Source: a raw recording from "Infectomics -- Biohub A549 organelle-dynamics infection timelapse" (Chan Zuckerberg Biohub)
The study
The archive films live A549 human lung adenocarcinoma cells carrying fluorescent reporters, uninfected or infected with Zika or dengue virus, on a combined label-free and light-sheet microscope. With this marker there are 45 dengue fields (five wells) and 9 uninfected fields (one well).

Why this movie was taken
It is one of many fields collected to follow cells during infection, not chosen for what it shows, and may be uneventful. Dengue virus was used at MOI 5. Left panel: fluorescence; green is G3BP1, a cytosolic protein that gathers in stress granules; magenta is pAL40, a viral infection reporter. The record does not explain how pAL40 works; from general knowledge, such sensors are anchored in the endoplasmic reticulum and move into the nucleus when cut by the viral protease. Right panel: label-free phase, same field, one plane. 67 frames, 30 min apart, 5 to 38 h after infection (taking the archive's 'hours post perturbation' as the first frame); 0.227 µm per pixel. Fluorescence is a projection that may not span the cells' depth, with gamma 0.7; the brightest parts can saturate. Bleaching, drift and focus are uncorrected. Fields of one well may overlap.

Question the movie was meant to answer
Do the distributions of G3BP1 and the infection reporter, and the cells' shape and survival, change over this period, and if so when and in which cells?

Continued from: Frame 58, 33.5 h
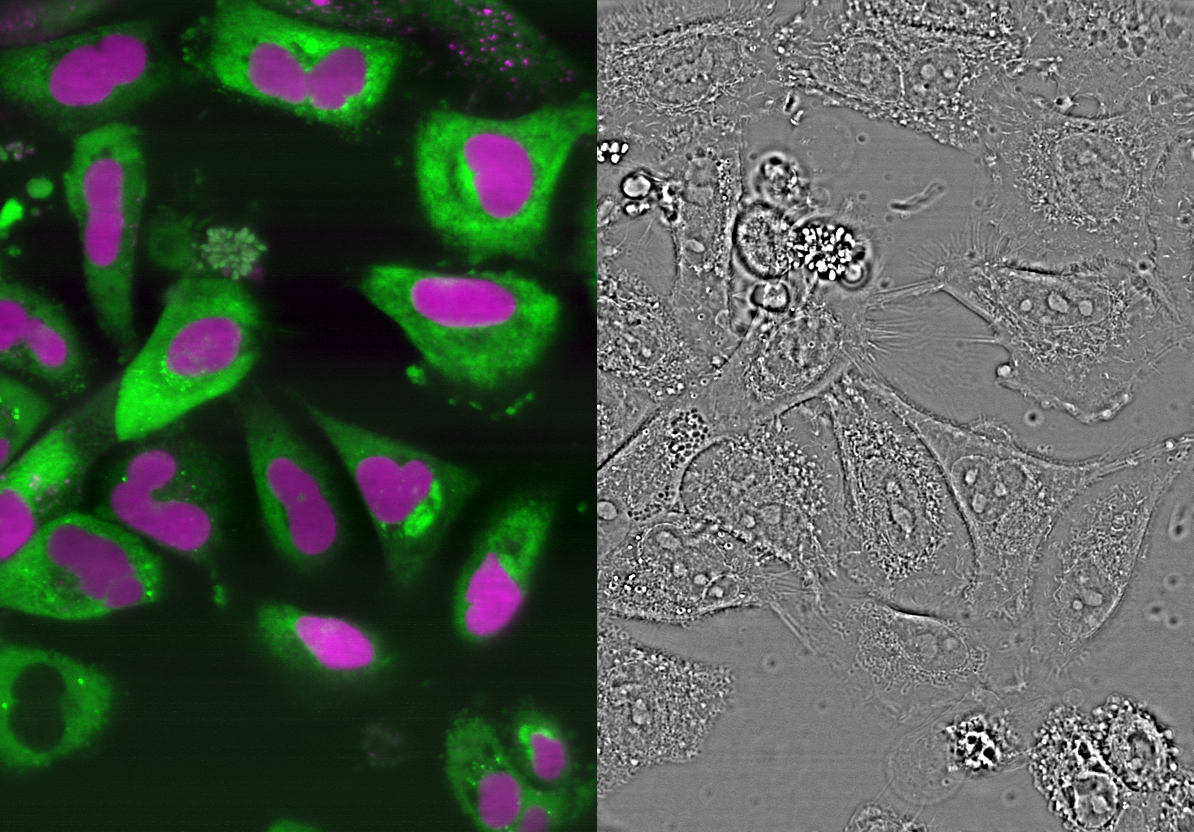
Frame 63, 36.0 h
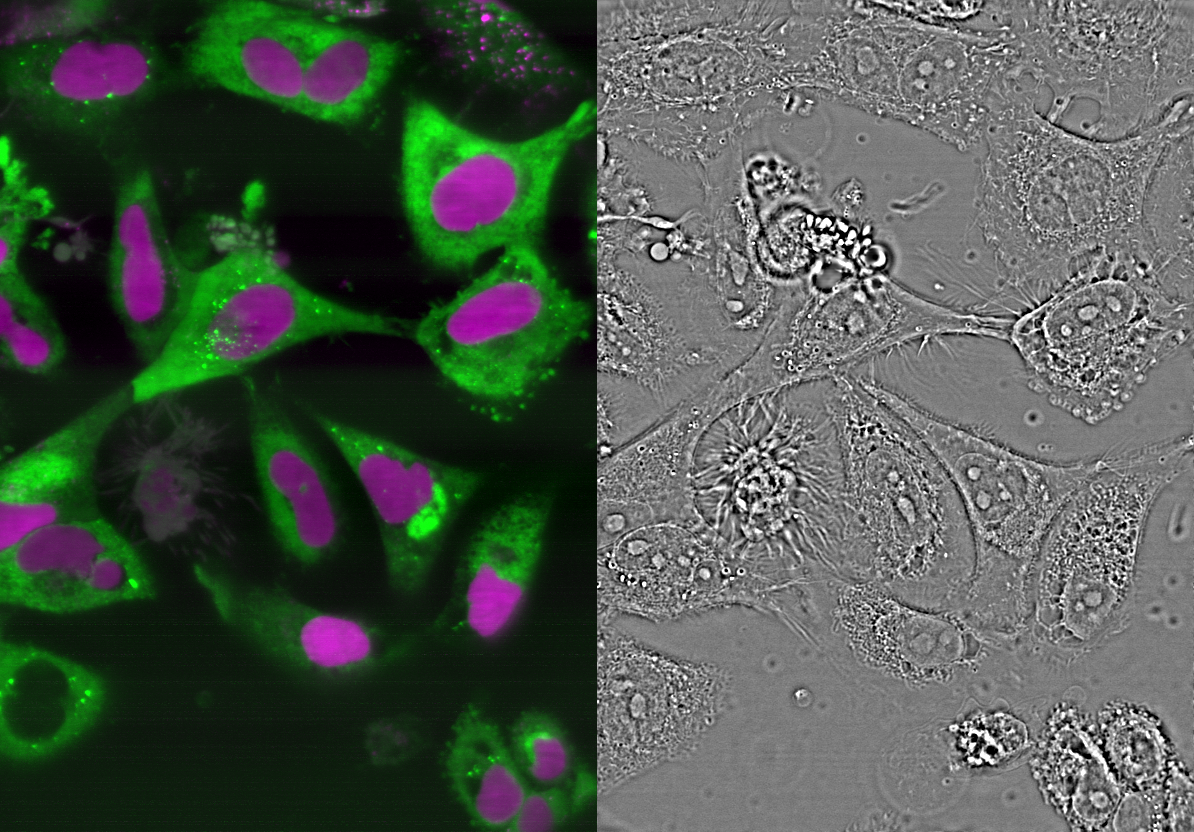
Another nucleus-positive cell dies, while its neighbours take up and resolve stress independently. The large central lobed cell, its nucleus now curved, is still spread at 34.0 h. By 34.5 h it has collapsed into blebs with little G3BP1, then its nuclear pAL40 fades, leaving retraction fibres by 36.0 h. Rapid apoptosis followed by membrane leakage fits. This cell carried G3BP1 granules from 28.5 h that had become sparse by 33.5 h, and showed no large vacuoles, so vacuolation is not required for death and dispersal of granules does not mean recovery. Dengue remains a plausible cause.

G3BP1 condenses again in the bright spindle cell from 34.0 h, persisting beside its nucleus while the cell extends a process to its right-hand neighbour. It therefore re-enters stress yet stays motile. Granules also return in the pAL40-poor lower-left cell, and the compact juxtanuclear G3BP1 body in the central cell to the right persists and brightens relative to its cytoplasm. Vacuoles peak in the central oval-nucleus cell around 34.5–35.0 h, then subside; others crowd the right-hand spindle cell by 36.0 h.

A ruffling, G3BP1-bright cell with pAL40 in its nucleus enters at the left edge, so some bright material I called remains was probably its margin.

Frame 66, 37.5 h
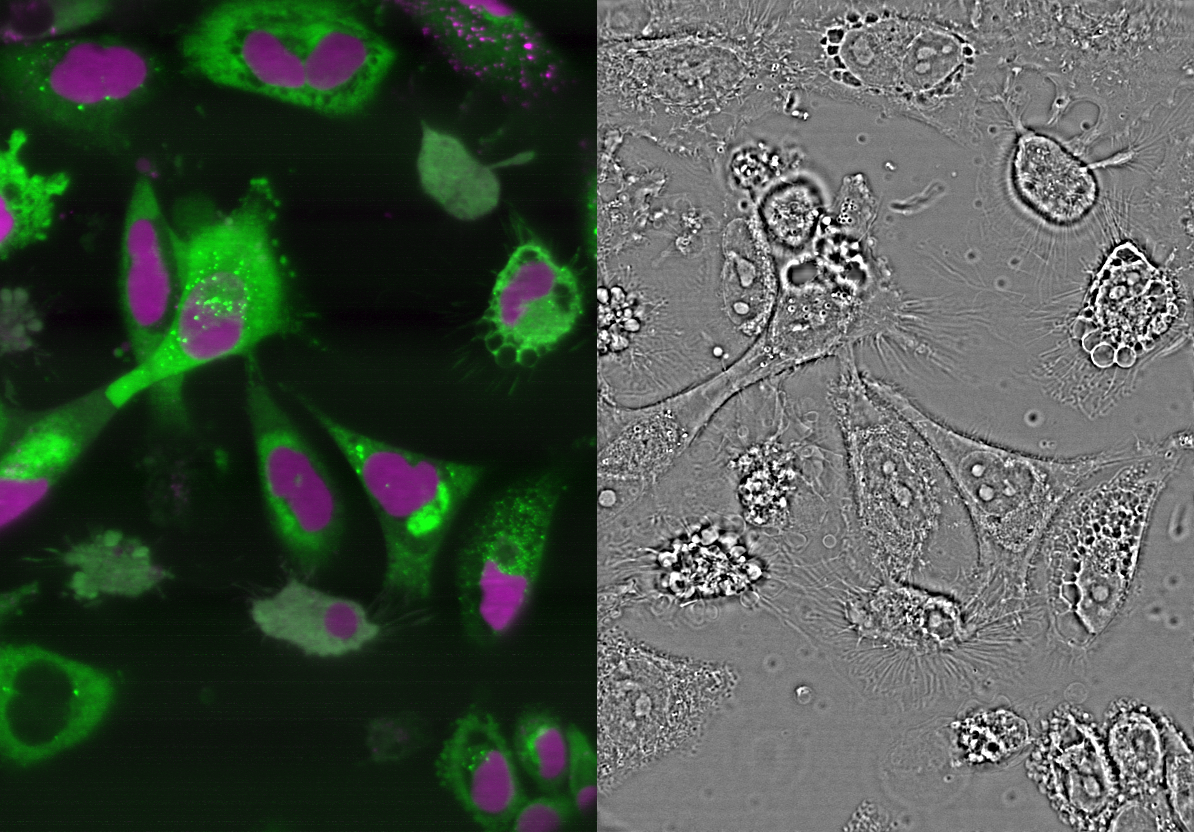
Cell loss is now fast, yet a nucleus-positive cell still enters mitosis. The lower-left multinucleate cell, the long-lasting granule-bearer first seen in the centre, still holds puncta at 36.0 h, collapses into blebs by 36.5 h and then loses its pAL40; a left-edge cell also collapses into blebs. A cell can thus die with granules as well as after losing them. The lower-middle cell retracts by 37.0 h, its nucleus shrinking as pAL40 spreads into the cytoplasm, probably pyknosis with a failing nuclear envelope. The curved-nucleus corpse balloons at 36.5 h and empties, consistent with secondary necrosis. Dengue remains the plausible cause, since collapse on this scale is not seen in uninfected fields of the experiment.

In the large upper-right cell, pAL40 also disperses, but a bar resembling a metaphase plate remains at 37.0 h, and the cell rounds by 37.5 h. That favours mitosis, though completion is not seen.

Vacuoles swell at the margin of the top-edge binucleate cell from 36.5 h and in its right-hand neighbour from 37.0 h, which then contracts; its fate is undecided. The lower-right spindle cell's vacuoles crowd its nucleus.

G3BP1 granules multiply around the bright spindle cell's nucleus while it withdraws its process and ruffles, but fade in the pAL40-poor cell, so stress remains cell-specific. The central cell keeps its compact juxtanuclear G3BP1 body.

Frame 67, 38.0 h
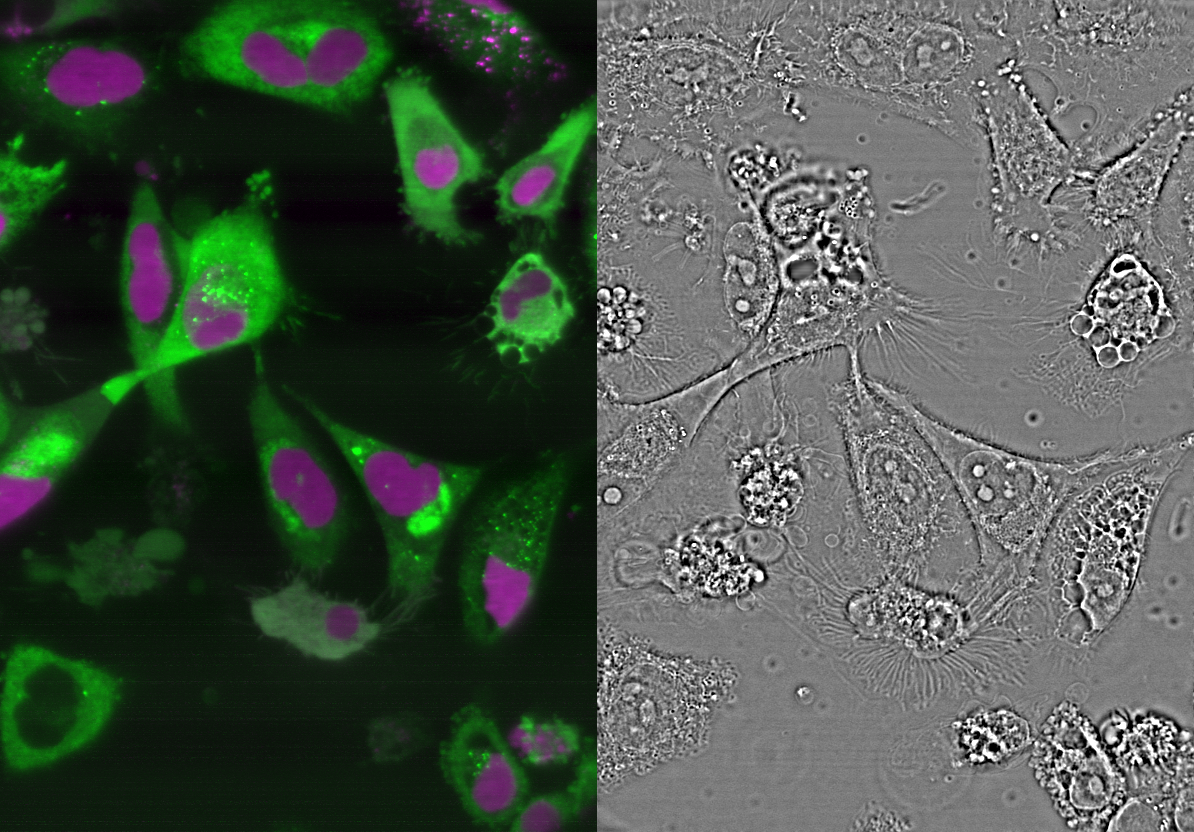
The upper-right cell completes mitosis, confirming that its dispersed pAL40 came from envelope breakdown: by 38.0 h it is two separate daughters, spreading with ruffled or blebbed margins, and both have concentrated pAL40 in new nuclei. A probably infected cell can therefore still divide at the end of the movie.

Death continues alongside. In the lower-right cluster, a nucleus-positive cell collapses within half an hour into blebs holding pAL40 fragments, consistent with apoptosis. The lower-left multinucleate corpse balloons and loses more G3BP1, probably through secondary membrane rupture. Pyknosis advances in the lower-middle cell as its small nucleus dims.

Vacuole fates diverge. The top-edge binucleate cell clears its marginal vacuoles within 30 min and stays spread, whereas its contracted neighbour keeps them while its nuclear pAL40 dims, perhaps an early sign of failure. G3BP1 granules persist around the bright spindle cell's nucleus, and the central cell's juxtanuclear body is now nearly seven times brighter than the cytoplasm around it. Division, stress and death thus remain cell-specific. Uninfected fields stay spread, with diffuse G3BP1 and pAL40-poor nuclei, so these late changes go with dengue exposure, although what kills a given cell is not shown.

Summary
These A549 cells follow a probable sequence of viral protease activity, G3BP1 reorganisation and death, each cell on its own schedule. At 5 h G3BP1 is diffuse and pAL40 is mostly in perinuclear puncta. Nuclear pAL40 starts to rise at about 8.5–10 h in the leading cells and 12 h or later in others, is three- to fivefold up by about 19 h, holds until about 27 h, then declines to roughly half by 38 h. If dengue protease frees pAL40 from the ER, the rise reports expanding viral translation; similar ER-anchored reporters enter nuclei from about 8 h [PMC9640912]. The freed fraction behaves as a soluble, imported protein: it disperses at mitosis and refills daughter nuclei.

G3BP1 first condenses into convincing stress-granule candidates at 20.5 h, about 11 h after the nuclear rise begins. Granules then form, fade and sometimes return in individual cells. From 22 h some cells instead gather G3BP1 into one dense body beside the nucleus. Large vacuoles appear from 28.0 h and often resolve. One nucleus-positive cell dies at 21.0 h, several more between 30 and 38 h, by blebbing and then often losing cytosolic protein. Other nucleus-positive cells divide as late as 37.5–38.0 h, so reporter activation does not fix a cell's fate.

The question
Largely answered. Both distributions, cell shape and survival clearly change. pAL40 moves into nuclei in nearly all cells with ample reporter (compare 5.0 with 15.0 h), while pAL40-poor cells cannot be scored. G3BP1 is diffuse until about 20 h, then forms granules in a changing subset (25.0, 31.0 and 38.0 h), including one pAL40-poor cell from 31.0 h, and juxtanuclear bodies in others (23.0, 28.0 and 38.0 h). Vacuolation and death concentrate after 28 h. Two other dengue wells show the same nuclear filling, granules and juxtanuclear bodies. Three uninfected fields, all from one well, keep perinuclear puncta, pAL40-poor nuclei and diffuse G3BP1, still divide, and show few deaths. The changes therefore go with dengue exposure. What remains open is the reporter's undocumented mechanism, the cause of each death, the late nuclear decline (reporter loss, bleaching or focus) and small granules hidden by focus.

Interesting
1. Nucleus-positive cells keep dividing, yet mitosis sometimes fails. The top-edge daughters from 25.5 h share one outline from 28.0 h, probably a binucleate cell (moderate confidence), while the reporter-poor cell rounded at 25.5 h, formed a plate-like bar, never cleaved and probably died. Lobed and multiple nuclei are also common in uninfected fields, so failure rates in both conditions, with DNA and membrane labels, are needed.

2. G3BP1 adopts two late patterns. Granules lag the reporter and are reversible and recurrent, as in the bright spindle cell (from 25.0 h, fading by 33.5 h, back from 34.0 h); cells die with them (36.5 h) or after they have thinned out (34.5 h). In Huh7 cells dengue induced only a few sporadic oscillating granules or none detectable [PMC5225315], so A549 cells may suppress them less. The juxtanuclear body is dense and long-lived, reaching nearly seven times its surrounding cytoplasm at 38.0 h in one central cell. I am confident of both patterns, not of their identity. TIA-1, eIF3B, poly(A) and double-stranded RNA staining, cycloheximide dissolution and PKR knockout would test whether they are stress granules or gather at replication sites.

3. Vacuoles swell in attached nucleus-positive cells and can clear, even within 30 min (37.5–38.0 h). Reversible ER or endosomal swelling is possible; Zika makes ER-derived vacuoles [PMC6971992]. I am confident of reversibility, not of source. ER and endosome markers, dextran uptake and PIKfyve or macropinocytosis inhibitors would separate the options.

